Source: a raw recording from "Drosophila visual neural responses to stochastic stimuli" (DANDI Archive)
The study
The authors alter ion channel expression in single cell types of the Drosophila motion-detection circuit and ask how the timing of excitatory and inhibitory inputs relates to the speed tuning of motion detection. Mi1 neurons are excitatory medulla inputs to the direction-selective T4 cells, which respond to moving light edges.

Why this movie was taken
It is one of many recordings of visual responses in control and manipulated flies; nobody chose it for what it shows, and it may be uneventful. A living female fly expresses a dominant-negative Shaker potassium channel in Mi1 (Mi1_GC6f_ShDN). Its Mi1 neurons in the optic lobe carry GCaMP6f (grey, brighter when calcium rises), imaged by two-photon at 930 nm. One panel. The session used visual stimuli, but what was shown during this clip, and when, is not stored. The clip lasts 59.69 s (195 frames, about 0.31 s apart), from raw frames 1581-2360 of 10105. Four raw frames are averaged into each, so faster changes are blurred. Times assume 13 Hz; the series header says 3 Hz, taken to be an error. Frames appear already motion-corrected, which can leave black margins and jumps; bleaching is uncorrected. Contrast is fixed within this movie but differs between movies. Uniform flicker or horizontal stripes are probably stray stimulus light. Scale not recorded; the picture may be rotated or mirrored.

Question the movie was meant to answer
How does the calcium signal of Mi1 neurons carrying this channel manipulation behave over time during a visual stimulus session, and where in the field does it change?

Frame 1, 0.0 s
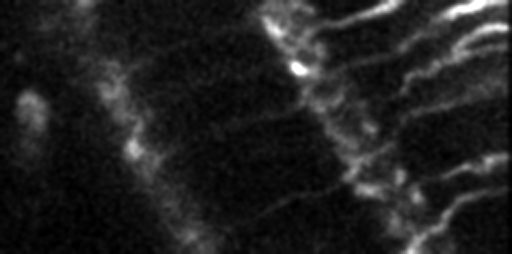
Mi1 neurons repeat once per visual column in the medulla, each sending a neurite across the layers and branching at set depths. In other work, Mi1 arbors lie mainly in layers M1, M5 and M9/10, receiving input in the first two and giving output in the last (PMC6845231). Mi1 depolarises when its patch of visual field brightens. Light hyperpolarises L1, a lamina cell that inhibits Mi1, so brightening lifts that inhibition, and darkening has the opposite effect (PMC6079023, PMC6845231). Mi1 then excites T4 dendrites in M10, probably through acetylcholine (PMC5435463). Calcium rises with depolarisation, so GCaMP6f reports the response, somewhat smoothed. Dominant-negative Shaker should weaken a fast-inactivating potassium current that normally helps shape voltage responses, so it may alter their size or timing. The clip alone, without a control, cannot show that effect.

Here the Mi1 population forms two arbor bands, crossed by roughly parallel neurites of individual columns. The neurites are thick and bright on one side of the brighter, lumpy band, but thin and faint between the bands. Which layers these are is uncertain; the isolated blob beyond the dimmer band could be a cell body or another arbor cut by the plane. One varicosity-like spot far outshines its neighbours, perhaps from high calcium, but indicator level, process thickness and focal depth could also explain it. With one frame, this is only a baseline, and whether any column is responding is unknown.

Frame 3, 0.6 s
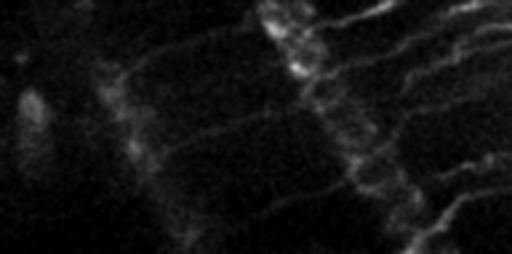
The Mi1 population dims across both arbor bands and the thick neurites, mostly between 0.3 and 0.6 s, through a calcium fall, a small shift in tissue depth, or both. If depolarisation ended, calcium entry would stop and clearance could lower GCaMP6f fluorescence about this fast. The outstanding varicosity and the brightest dimmer-band spot lose roughly half their signal, and the arrangement of arbors in the brighter band is largely preserved, which fits calcium.

Yet the other columns lose nearly as much, and two thin neurites between the bands become easier to trace, now reaching the dimmer band. Calcium loss would not bring new stretches of neurite into view, so the brain probably also moved slightly in depth. The isolated blob lengthens and keeps most of its brightness, as a shift would allow, although a structure outside the response would also be spared.

The varicosity stays among the brightest in its band, so it is not yet clearly a transient responder. The earlier contrast between thick, bright neurites and faint inter-band ones may partly reflect focal depth.

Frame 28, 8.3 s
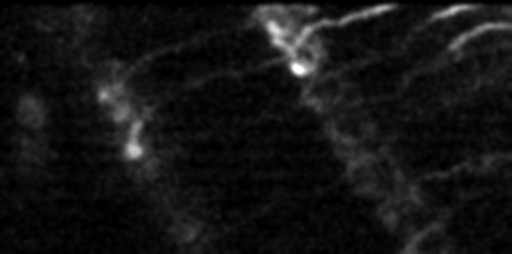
A group of neighbouring Mi1 columns at one end of both bands very probably depolarises and raises calcium in both of its arbors, just as stimulus light appears. The population first dims further by 1.8 s and recovers unevenly by 4.3 s. Between 4.6 and 6.2 s the outstanding varicosity more than doubles, the dimmer-band spots at the same end rise about threefold, and both stay bright to 8.3 s. Faint horizontal stripes, probably stray stimulus light, begin at 4.9 s and persist. The dark tissue between the arbors gains no general signal, so the stray light itself does not account for the rise. One onset cannot prove that the light drives these cells, but the timing fits Mi1's response to brightening.

The response is local. The rest of the brighter band, the thick neurites toward its far end and the isolated blob do not gain, and several fade.

A forked neurite sharpens beside the varicosity, a different inter-band neurite now reaches it, and a short process appears in the dimmer band. A small depth shift therefore probably adds to the picture without explaining the selective rise.

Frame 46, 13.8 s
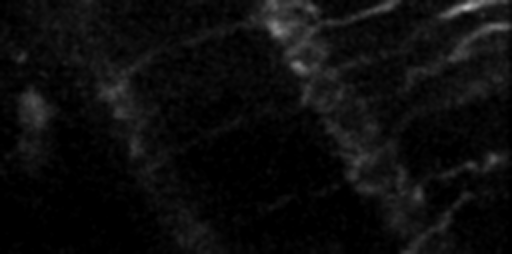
The responding Mi1 columns lose their lead as the stimulus light goes off, very probably because their calcium falls as depolarisation wanes. The stripes attributed to stray light are last strong at 9.5 s and gone by about 10 s. Between 8.3 and 10.2 s the outstanding varicosity and the bright process in the dimmer band fade together, losing roughly half their signal or more, as expected if arbors of the same columns share a voltage signal. At 9.2 s the forked neurite and the inter-band neurite reaching the varicosity keep nearly the same layout while both arbors are already dimmer. The fall thus begins before the light ends, perhaps through adaptation, with small depth shifts adding fluctuation. At 12.0 s that layout largely returns, but the varicosity is still far below its 8.3 s level.

Between 10.5 and 11.1 s the rest of the brighter band, several thick neurites and the isolated blob brighten, then dim by 12.0 s. Release from inhibition when the light ends is possible, but different neurites come into view then, so movement explains it as well. By 13.8 s all structures dim together within one frame and the varicosity's inter-band neurite is lost, so sampling is still shifting.

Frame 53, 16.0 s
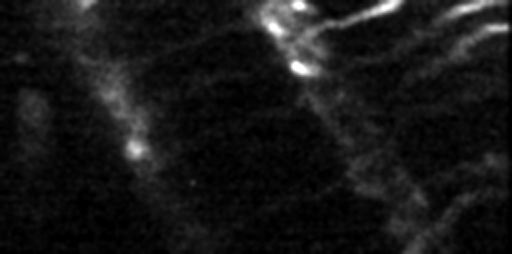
The same group of neighbouring Mi1 columns very probably depolarises again as stimulus light returns, raising calcium in both of their arbors. The faint stripes reappear at about 14.8 s and strengthen. The outstanding varicosity and a spot in the dimmer band rise together from 15.1 s, and by 16.0 s the varicosity is about twice and the spot more than twice as bright as at 14.8 s. The thick neurite serving this part of the brighter band follows. Both spots were already visible in place at 14.8 s, so they brighten where they are. The first local rise also began as the stripes appeared, which makes a response to the stimulus much more likely than chance fluctuation.

Over the same step, the other columns in the brighter band lose about a third of their signal by 15.4-15.7 s but keep their outline. Mi1 is known to hyperpolarise when light decreases (PMC6079023), so these columns may see a darker part of the stimulus, or may be inhibited by activity elsewhere. The isolated blob and some inter-band neurites also fade, however, so a small depth shift may contribute.

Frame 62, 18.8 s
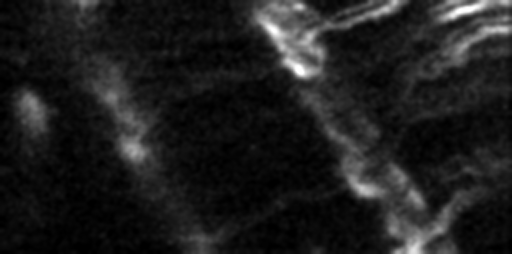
Mi1 columns along the rest of the brighter band gain signal while the responding group stays active, so calcium may now be rising in more columns, mixed with tissue movement. The stripes persist throughout, so the stimulus probably continues. The outstanding varicosity and the dimmer-band spot stay bright to 16.9 s, drop at 17.2-17.5 s, then recover by 18.5 s, when the varicosity slightly exceeds its earlier level. The thick neurites blur during this dip, and so brief a loss and recovery points to movement rather than an ended response.

From 17.8 to 18.8 s, the curved arbors farther along the band more than double in brightness, and the far-end thick neurite nearly doubles. Their outlines were already recognisable at 16.6 s, which favours a real calcium rise, perhaps as light reached their part of visual space. Yet the isolated blob brightens too, thick neurites resolve into paired processes, and an inter-band neurite becomes traceable to the dimmer band, all pointing to a depth shift. The gain could therefore be either, and it adds to the dominant group's activity rather than replacing it.

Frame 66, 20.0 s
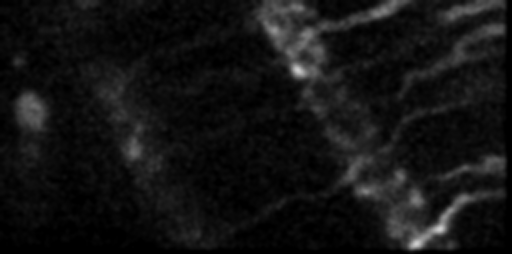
The responding group of Mi1 columns loses calcium as the stimulus light ends, very probably because its depolarisation stops, while a depth shift changes which neurites are sampled. Its varicosity and dimmer-band spot fluctuate after 18.8 s and then fall by about a third or more between 19.7 and 20.0 s, exactly as the stray-light stripes vanish. The previous light period also closed with a fall in these columns.

In that last step, paired thick neurites give way to sharp single ones, other columns' thin processes become traceable toward the brighter band, and an inter-band neurite nearly lost at 19.4-19.7 s reappears. Calcium clearance would not redraw these paths, so the tissue probably moved too; the new dark margins fit this.

The columns farther along the band behave differently. Their arbors keep about two thirds of their 18.8 s signal, and the far-end thick neurite loses almost none. Their gain was therefore more than a momentary flicker, through lasting calcium, a favourable plane, or both. The isolated blob likewise stays bright, so it does not follow the dominant columns.

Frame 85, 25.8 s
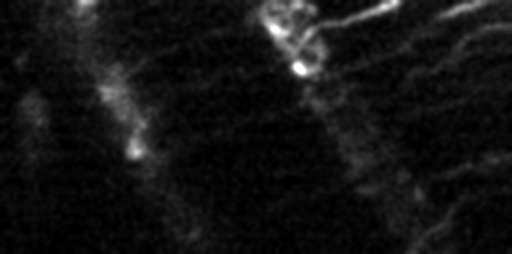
The same group of neighbouring Mi1 columns very probably depolarises again as stimulus light returns, raising calcium in both of their arbors. From 20.0 to 24.3 s, without stripes, these columns fluctuate and decline. The stripes return at 24.6-24.9 s, and between 24.9 and 25.8 s the outstanding varicosity, the looped arbor around it, its thick neurite and a stretch of the dimmer band roughly double together. The varicosity and forked neurite already had this layout at 24.9 s, so changed sampling explains the rise poorly.

This is the third local rise, each about 10 s after the last and each beginning as stripes appear. A stimulus that alternates on and off every 5 s or so, and that reaches these columns' receptive fields, is the best explanation.

The thick neurites toward the band's far end lose more than half their signal between 24.6 and 25.5 s, other arbors dim and the isolated blob fades. The same split accompanied the second light onset, so suppression of these columns is plausible, through inhibition or a darker part of the stimulus. Stimulus-linked brain movement could contribute.

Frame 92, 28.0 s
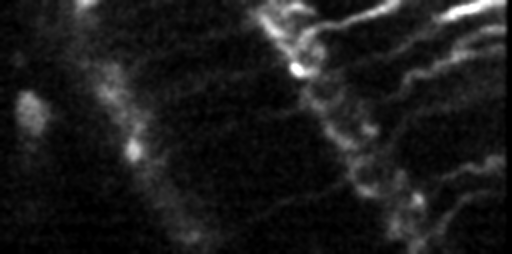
The remaining Mi1 columns regain signal while the previously dominant group stays bright, probably through a mix of rising calcium and a small shift in the tissue. The stray-light stripes persist, so the stimulus probably continues. Beyond the outstanding varicosity, arbors that were a haze at 25.8 s take on faint outlines by 26.2-26.5 s, then brighten most between 26.5 and 27.1 s. They dip at 27.7 s and rebound by 28.0 s. The isolated blob brightens from 26.2 s, before that step. Thick neurites separate into distinct processes, an inter-band neurite emerges near the band's far end, and a dark margin appears, all favouring movement.

The varicosity hardly changes to 27.7 s, and at 28.0 s it and its dimmer-band partner are at least as bright as at 25.8 s, so the response is sustained and the two groups of columns are not strictly opposed. That weakens the suppression I proposed at 25.8 s; blurring probably made some of the other arbors look dimmer then. As at 16.0-18.8 s, they brighten a few seconds after the dominant group, which could reflect light moving across visual space or movement recurring with the stimulus.

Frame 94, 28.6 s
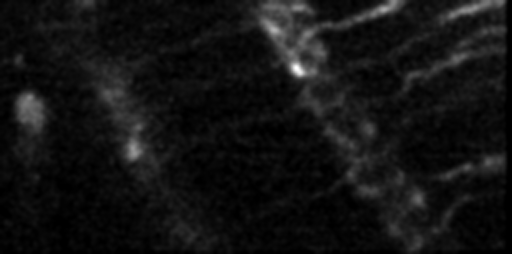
The Mi1 population drops from a one-frame peak at 28.0 s, most likely because the tissue shifts in depth, and the dominant columns' response has not clearly ended. By 28.6 s both arbor layers are dimmer, but most structures are only back near, or a little below, their 27.7 s level. The outstanding varicosity and its dimmer-band partner remain well above their brightness before this rise. The stray-light stripes are still present, so the stimulus probably continues.

At 28.3 s the forked neurite beside the varicosity blurs, while another column's thin process becomes traceable into the band there and different inter-band neurites emerge, as movement would cause. By 28.6 s the fork and looped arbor have largely regained their 28.0 s layout, yet the loop, the neighbouring arbors and the dimmer-band spots stay weaker. Some loss of calcium is therefore possible, through adaptation for example, but one inter-band neurite is now clearer than before, so a residual depth offset could also explain it.

The isolated blob loses proportionally less than the arbors, so it again does not follow them closely.

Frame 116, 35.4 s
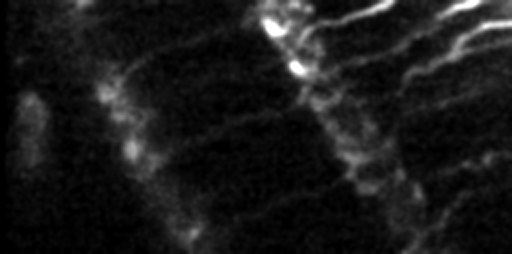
The dominant Mi1 columns first lose their calcium after the stimulus light ends, then very probably depolarise again when it returns. The stray-light stripes fade after 29.2 s, the outstanding varicosity holds to 30.2 s, and by 30.8 s it has lost more than half its signal and its dimmer-band partner nearly two thirds. Other arbors and the isolated blob dim in that step as well, so movement adds to it, but the dominant columns stay low to 31.7 s as expected once depolarisation has ended.

Without stripes, the arbors recover at 32.0 s with a second varicosity and different inter-band neurites in view, blur at 33.2 s, then return to nearly the 32.0 s layout at 34.2 s. Such reversible redrawing points to depth shifts.

Between 34.8 and 35.1 s the stripes return, and both varicosities and the dimmer-band spots about double or more. Other columns gain too, though less, the forked neurite reappears by 35.4 s and the dark margin switches sides, so movement still contributes. This fourth rise again comes about 10 s after the last and with the light. The brighter band's far end and its thick neurite hardly gain.

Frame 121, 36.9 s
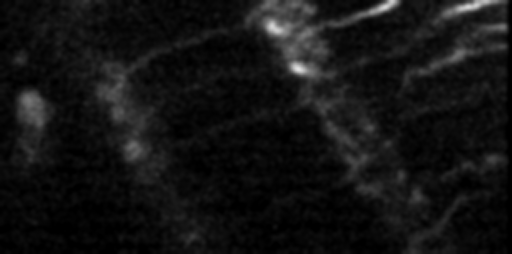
The dominant Mi1 columns probably stay depolarised, because the stimulus light continues, while tissue movement causes two brief drops in their signal. The stray-light stripes persist to 36.9 s. The whole population, isolated blob included, dims at 35.7 s and rebounds by 36.0 s. So brief a loss, shared by every structure, suggests movement rather than calcium clearing and refilling.

Both varicosities stay bright to 36.6 s and weaken by 36.9 s. In that last step the fork beside them blurs, one arm of a branched thick neurite fades far more than the other, and an inter-band neurite remains clear. Calcium alone would not do this. The blob grows compact and keeps its brightness as the arbors fade, and the dark margin switches sides again, also favouring a shift.

The second varicosity and the outermost dimmer-band spot decline more steadily from 36.0 s, when most local paths are still recognisable, losing roughly 40-55% by 36.9 s. Their calcium may be adapting despite continued light, although a changing plane could select against them. The dimmer band's far-end spot also fades by then, so its earlier brightness may have been partly sampling.

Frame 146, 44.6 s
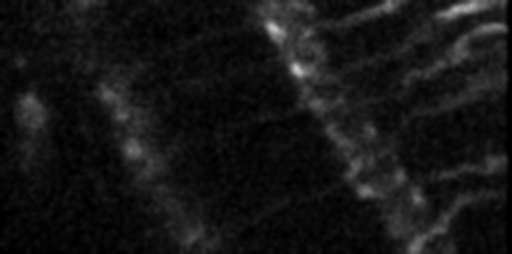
The outstanding varicosity's column holds raised calcium while the stimulus light lasts and loses it soon after the light ends, very probably as depolarisation stops. From 37.2 to 40.0 s the varicosity, its loop, its thick neurite and its dimmer-band partner stay bright. The stray-light stripes fade by about 40.0 s, and by 40.6 s the varicosity has lost nearly two thirds of its signal and its partner three quarters. The loop and fork broadly keep their layout and the isolated blob loses less, which favours calcium clearance, although other columns also dim in the last step and some movement probably adds to it. The second varicosity and the outer dimmer-band spots had already faded by 37.5 s and did not recover, so neighbouring columns may differ in how long they respond.

The dominant arbors stay low through 44.0 s, without stripes, although the thick neurite at the band's far end is stronger at 42.5 s, from its own activity or a depth shift. Between 44.0 and 44.6 s both varicosities and both bands brighten, far end included. A response is due on the 10 s rhythm, but the stripes have not yet returned and the fork is lost, so changed sampling explains much of this gain.

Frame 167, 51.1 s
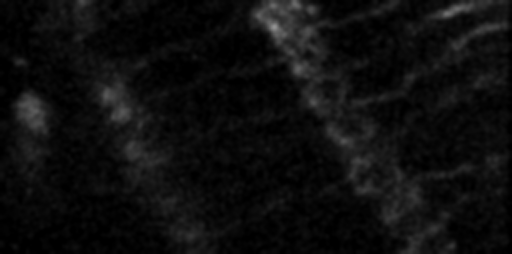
The dominant Mi1 columns complete a fifth cycle of calcium rise and fall, very probably depolarising with the stimulus light and recovering after it. The stray-light stripes return at 44.9 s and last to 49.8 s. Both varicosities in the brighter band and three spots in the dimmer band climb to a peak at 45.8-46.8 s. As the stripes appear, the thick neurites toward the brighter band's far end lose about a third of their signal, so those columns do not share the response and may be suppressed. At 46.8 s a thin neurite can be followed from the dominant part of the brighter band almost to the outermost spot, so the paired arbors probably belong to the same cells.

The fall has two stages. From 47.4 to 48.3 s, with stripes still present, the varicosities and outer spots weaken and then mostly hold. Adaptation is plausible, because the fork and loop at 49.8 s resemble those at 46.8 s. Then, just after the stripes vanish, the outstanding varicosity and its dimmer-band partner lose about half their signal between 50.2 and 50.5 s. By 51.1 s the fork has blurred and other neurites are clearer, so a depth shift probably adds to the final drop.

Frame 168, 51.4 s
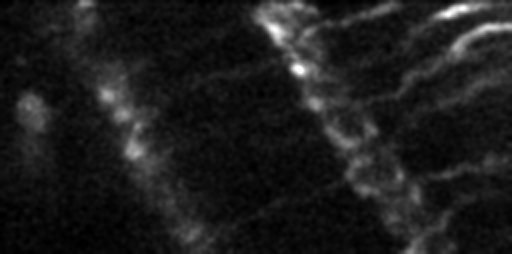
The Mi1 arbors and thick neurites regain signal within 0.3 s, most likely because the tissue shifts back in depth, with some calcium rise possible. The outstanding varicosity and its dimmer-band partner gain most, about threefold, but all of the brighter band, including its far end, and the other dimmer-band spots roughly double too. GCaMP6f could brighten this quickly with depolarisation, and the varicosity was already in place at 51.1 s. However, the fork beside it resolves again, the thick neurites sharpen, one inter-band neurite near the dominant columns disappears while another, toward the far end, becomes continuous, and the dark margin vanishes. Calcium alone would not redraw the paths this way.

The isolated blob and even the dark tissue between the arbors brighten in the same frame, so the gain is not selective for the dominant columns. The stray-light stripes are absent and the recovery comes only about 7 s after the fifth rise began, so it does not fit the roughly 10 s rhythm and should not be counted as a sixth response. It does show that the preceding low at 51.1 s was partly movement, added to the loss of calcium after the light ended.

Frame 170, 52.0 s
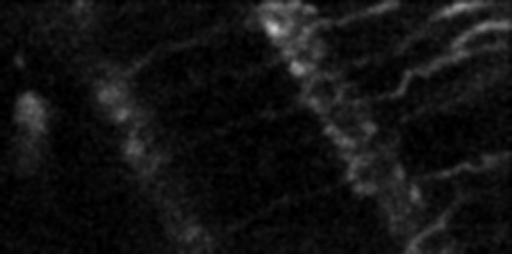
The Mi1 arbors lose most of the signal they had just regained, most likely because the tissue moves in depth again, with some calcium loss possible. The dimmer band and the far part of the brighter band weaken by 51.7 s, while the outstanding varicosity largely holds until then and falls by nearly half by 52.0 s. If depolarisation were ending, clearing calcium could dim arbors in both layers, but no stray-light stripes accompanied the brightening, so no stimulus need have ended.

A neurite near the dominant columns emerges at 51.7 s and by 52.0 s can be followed to the dimmer band, just as the one leading to the varicosity fades. A kinked neurite entering the brighter band also sharpens while its thicker neighbours dim, and the isolated blob loses far less signal than the arbors. Calcium loss would not reveal new paths.

The emerging neurite may be the one lost at 51.4 s, as if the tissue were returning toward its 51.1 s depth. So brief a recovery supports leaving it out of the stimulus-linked series.

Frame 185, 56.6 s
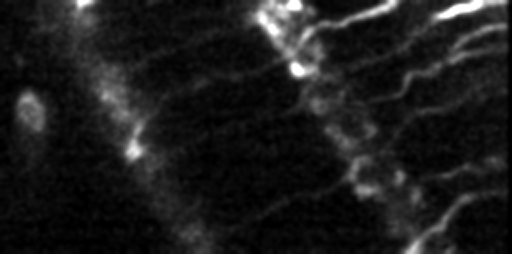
A sixth calcium rise very probably begins in the dominant Mi1 columns as stimulus light returns and they depolarise again. The arbors fade to a low at 53.5 s and partly recover by 54.2 s. The stray-light stripes reappear at 54.8-55.1 s, and between 55.1 and 55.4 s the outstanding varicosity and its dimmer-band partner nearly double. They dip at 56.0 s but remain above their 55.1 s level, with the loop and forked thick neurite bright beside them. The fork and loop were already recognisable at 55.1 s, which favours calcium over changed sampling. All six rises in this group have now come about 10 s apart and close to the return of the stripes, which strongly supports a repeating stimulus.

Other columns fade by 56.0 s, perhaps through inhibition or loss of light, but by 56.6 s they rebound while the dominant group climbs further. The far-end thick neurite strengthens and the isolated blob sharpens in that step, so a depth shift probably contributes. An inter-band neurite now runs from beside the varicosity almost to the bright dimmer-band spot, further evidence that these co-active arbors belong to the same cell.

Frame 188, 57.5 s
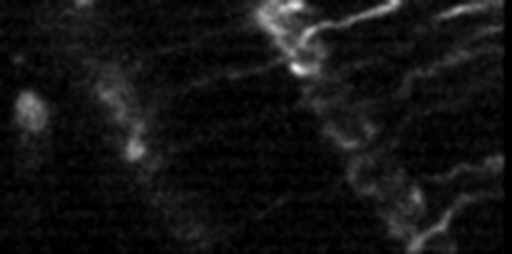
The Mi1 population loses signal across both arbor layers, most likely because the tissue shifts in depth while the dominant columns remain stimulated. The stray-light stripes are strong at 57.5 s, so nothing suggests that the stimulus has ended. The outstanding varicosity, its loop and its dimmer-band partner hold through 56.9 s, while the outer dimmer-band spots weaken slightly. By 57.2 s some other columns and thick neurites have faded, and the dominant group falls most clearly by 57.5 s, losing about a third of its signal.

The fork and loop largely keep their layout, so some decline in calcium could contribute. Yet the arbor beside the far-end thick neurite strengthens to 56.9 s as its ring-shaped neighbour fades. The inter-band neurite reaching the varicosity also becomes clearer by 57.2 s, while another just beyond it is lost at 56.9 s. Calcium loss alone would not reveal some processes and hide others.

The isolated blob dims only slightly. This drop comes about 2.5 s after the sixth rise began and during continued light, so, as at 36.9 s, it should not be taken as the end of the response.

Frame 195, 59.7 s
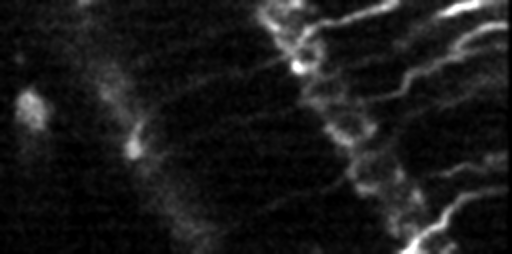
The dominant Mi1 columns remain active to the end of the clip, while other columns regain signal along the brighter band, mainly because the tissue shifts through depth, with a later calcium rise possible. Arbors and neurites brighten together to 58.2 s, drop at 58.5 s, then recover from 59.1 to 59.7 s, when ring-shaped arbors beyond the outstanding varicosity sharpen. A kinked neurite meanwhile gains a traceable link into the band, and a second process joining it overtakes the stretch beside it. Such uneven gains favour changed sampling.

Calcium may contribute, since these columns again strengthen a few seconds after the dominant group, as at 18.8 and 28.0 s. Their dimmer-band arbors gain only a diffuse haze, however, so matching rises in both layers are not shown.

The varicosity and its dimmer-band spot end bright and the stray-light stripes are still present, so the 57.5 s drop did not end the sixth response. The clip closes before its decline. The roughly 10 s rhythm is tied to the appearance of stimulus light, but what pattern was shown, and any effect of dominant-negative Shaker, remain unknown.

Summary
Mi1 neurons repeat once per visual column. In other work, light increments depolarise them by lifting inhibition from L1 (PMC6079023, PMC6845231), they excite T4, and calcium in their arbors follows voltage. Here, one group of neighbouring columns at one end of both arbor bands very probably responded six times to a repeating stimulus. Faint stripes, probably stray stimulus light, came on at about 4.9, 14.8, 24.9, 35.1, 44.9 and 54.8 s, for about 5 s in each completed cycle. The outstanding varicosity and the dimmer-band spots brightened within about 1-2 s of each onset, and fell after the light ended, most sharply at 19.7-20.0, 30.2-30.8, 40.0-40.6 and 50.2-50.5 s. On average the varicosity was about 1.5 times, and its dimmer-band partner about 1.9 times, as bright with stripes as without. The dark tissue between arbors hardly changed, so stray light did not create the signal. Both arbors rose together, as expected if voltage spreads through each cell to both layers. Tissue movement in depth often redrew neurites and accounts for much of the faster fluctuation, including 17.2, 35.7, 51.4 and 52.0 s; the fall at 0.6 s could be movement, calcium loss or both. Other columns brightened at 18.8, 28.0 and 59.7 s, with calcium and movement hard to separate. The sixth response was still under way when the clip closed.

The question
The movie answers it partly. Calcium in these Mi1 neurons very probably rises and falls every 10 s, in step with stimulus light, in one group of columns and in both of their arbor layers. The rest of the brighter band shows no consistent rise with the light. The strongest evidence is the six local rises at light onset, several with recognisable neurite layouts (14.8-16.0, 24.9-25.8, 55.1-55.4 s), and the falls just after it ends. In another recording from this fly the stripes cycled similarly but no clear group of columns followed, so the response depends on which columns are imaged. Changes in other columns and in the isolated blob remain ambiguous, because neurites appear and vanish with them. Response amplitude is unreliable; duration roughly matches the light, blurred by movement. The stripes time the light but not its pattern or place in visual space. The control recording examined showed rises on a different schedule and no such stripes, so no effect of dominant-negative Shaker can be judged.

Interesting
First, neighbouring columns may differ in how long they respond. The outstanding varicosity and its dimmer-band partner mostly stayed up while the light lasted, whereas the second varicosity and the outer dimmer-band spots tended to sag earlier, most clearly at 36.0-37.5 and 46.8-48.3 s. They may see different parts of a moving stimulus or adapt differently, or the plane may drift. My confidence is moderate to low. Receptive-field mapping and volumetric imaging would separate these.

Second, thick neurites toward the band's far end often dimmed as the light appeared, as at 24.9 and 44.9 s, and other columns strengthened a few seconds later at 18.8, 28.0 and 59.7 s. This could be inhibition or darkening followed by light crossing visual space, or movement that recurs with the cycle. It was not seen at every onset, so my confidence is low. In another fly of this genotype, much of the field dimmed while similar stripes were present, so suppression is possible. Moving bars at several speeds, with a calcium-insensitive red marker, would test it.

Third, the outstanding varicosity stayed brighter than most of its band even between rises, as at 22-24 s. It might hold locally higher calcium, perhaps at a synapse-rich site, or simply be thicker or richer in indicator. My confidence is low. Ratiometric imaging, synaptic labelling and comparison with control Mi1 neurons could distinguish these.

